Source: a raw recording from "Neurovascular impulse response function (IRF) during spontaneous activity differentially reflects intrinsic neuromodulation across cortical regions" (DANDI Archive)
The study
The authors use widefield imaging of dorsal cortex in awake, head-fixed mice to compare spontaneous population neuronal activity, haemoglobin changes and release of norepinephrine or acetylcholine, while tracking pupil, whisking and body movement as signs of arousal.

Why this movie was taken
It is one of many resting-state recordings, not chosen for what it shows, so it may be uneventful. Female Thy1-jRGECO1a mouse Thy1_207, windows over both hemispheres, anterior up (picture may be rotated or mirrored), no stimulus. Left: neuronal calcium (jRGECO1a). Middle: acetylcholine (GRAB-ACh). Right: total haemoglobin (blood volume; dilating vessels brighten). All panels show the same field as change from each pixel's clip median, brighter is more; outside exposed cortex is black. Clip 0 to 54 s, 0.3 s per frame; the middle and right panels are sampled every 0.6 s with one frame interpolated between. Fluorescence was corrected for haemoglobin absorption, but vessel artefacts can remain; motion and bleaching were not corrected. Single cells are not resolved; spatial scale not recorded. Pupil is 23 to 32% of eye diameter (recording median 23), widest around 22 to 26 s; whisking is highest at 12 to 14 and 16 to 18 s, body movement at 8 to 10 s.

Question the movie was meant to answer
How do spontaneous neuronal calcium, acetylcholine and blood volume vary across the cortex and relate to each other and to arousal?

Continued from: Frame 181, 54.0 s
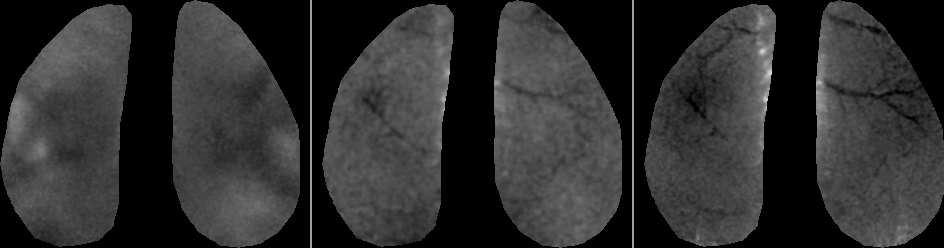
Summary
Pyramidal neurons, cholinergic axons and vessels operated on different timescales. Calcium switched between mostly bilateral networks within 0.3 to 1 s. Anterolateral surges dominated early (0.6, 3.9 to 5.1, 6.6, 10.2, 13.2 to 14.1 s), with large multifocal bursts at 6.0 s and as movement began (8.7 s) and a one-sided burst during whisking (16.2 s). From 18.3 s, central bursts in the patch and usually its mirror focus recurred (19.2, 20.7, 21.9, 32.1, 42.3, 43.5, 45.0, 46.2, 47.7, 50.1, 51.6, 52.8 s), often 1 to 1.5 s apart and followed by marginal activity or quiet. A posterior burst came at 24.3 s. Shared thalamic or callosal drive is probable.

Blood volume followed calcium by about 0.9 s until about 27 s, including over the central foci at 19.2 and 21.6 s. Anterolateral arterial trees were full to about 18 s, then drained. Later bursts had no clear focal response, and fast cortex-wide swings dominated. Large vessels darkening late converge on the midline and are probably veins, which are known to drain into the sagittal sinus [PMC11931294].

Acetylcholine signal varied broadly and together in both hemispheres, with plausible release at 6.0, 9.0, 16.2, 22.2, 26.4, 46.2 and 51.6 s, when it rose or stayed high without matching blood volume.

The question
The movie answers this partly. Calcium is regional and fast, acetylcholine is diffuse, and blood volume combines local lagged filling, cortex-wide swings and a slow decline. Outside the anterolateral trees, calcium and blood averages correlate at about 0.5 to 0.6 with a 0.9 s lag before 27 s, and hardly at all afterwards. Their maps match best at 18.3 to 19.2 and 20.7 to 21.6 s; they separate at 32.1 to 36.6 and 42.3 to 49.8 s. Acetylcholine fluctuations in the same tissue follow average calcium with no resolvable lag at 0.6 s sampling, even after blood volume is regressed out (correlation about 0.8). That suggests shared state changes, though optical crosstalk, vessel artefact and uncorrected bleaching limit it. Arousal links are only suggestive: a burst at movement onset (8.7 s) and raised acetylcholine signal with whisking (16.2 s). Elsewhere, cholinergic axons track whisking and pupil through a common signal [PMC10238096], but here neither whisking nor pupil predicted the acetylcholine signal well, and strong bursts also occurred long after the pupil was widest.

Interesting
1. The patch fires repeatedly with a granular texture and a sharper border than its usual mirror focus (21.9 s). Its blood volume rose more than its surroundings after the strongest bursts (21.6 s) but not clearly after 32.1 or 42.3 s. The same texture appears on both sides in another recording of this mouse and in a second mouse, so it is probably a normal limb area with superficial signal. Confidence is high in recurrence, moderate in identity, low in why coupling varied. Sensory mapping, two-photon imaging and longer recordings would test this.

2. Central cortex often falls low as the margins become active (54.0 s), and stayed mostly low from about 34 to 40.5 s, with brief recoveries, before a strong burst (42.3 s). One trough already existed before its burst (31.5 s), which favours changing thalamic drive over adaptation. Confidence is moderate in the alternation, low in mechanism. Thalamic recording and silencing would separate these.

3. An anterolateral spot opposite the patch loses blood relative to its surroundings from about 18 s and is low in all three signals late in the clip (42.9, 54.0 s). It could be a local vascular or metabolic change, or haemoglobin artefact. Its calcium depth varies with activity, so I am unsure. Oxygenation maps, a ligand-insensitive sensor and two-photon vessel imaging would test it.

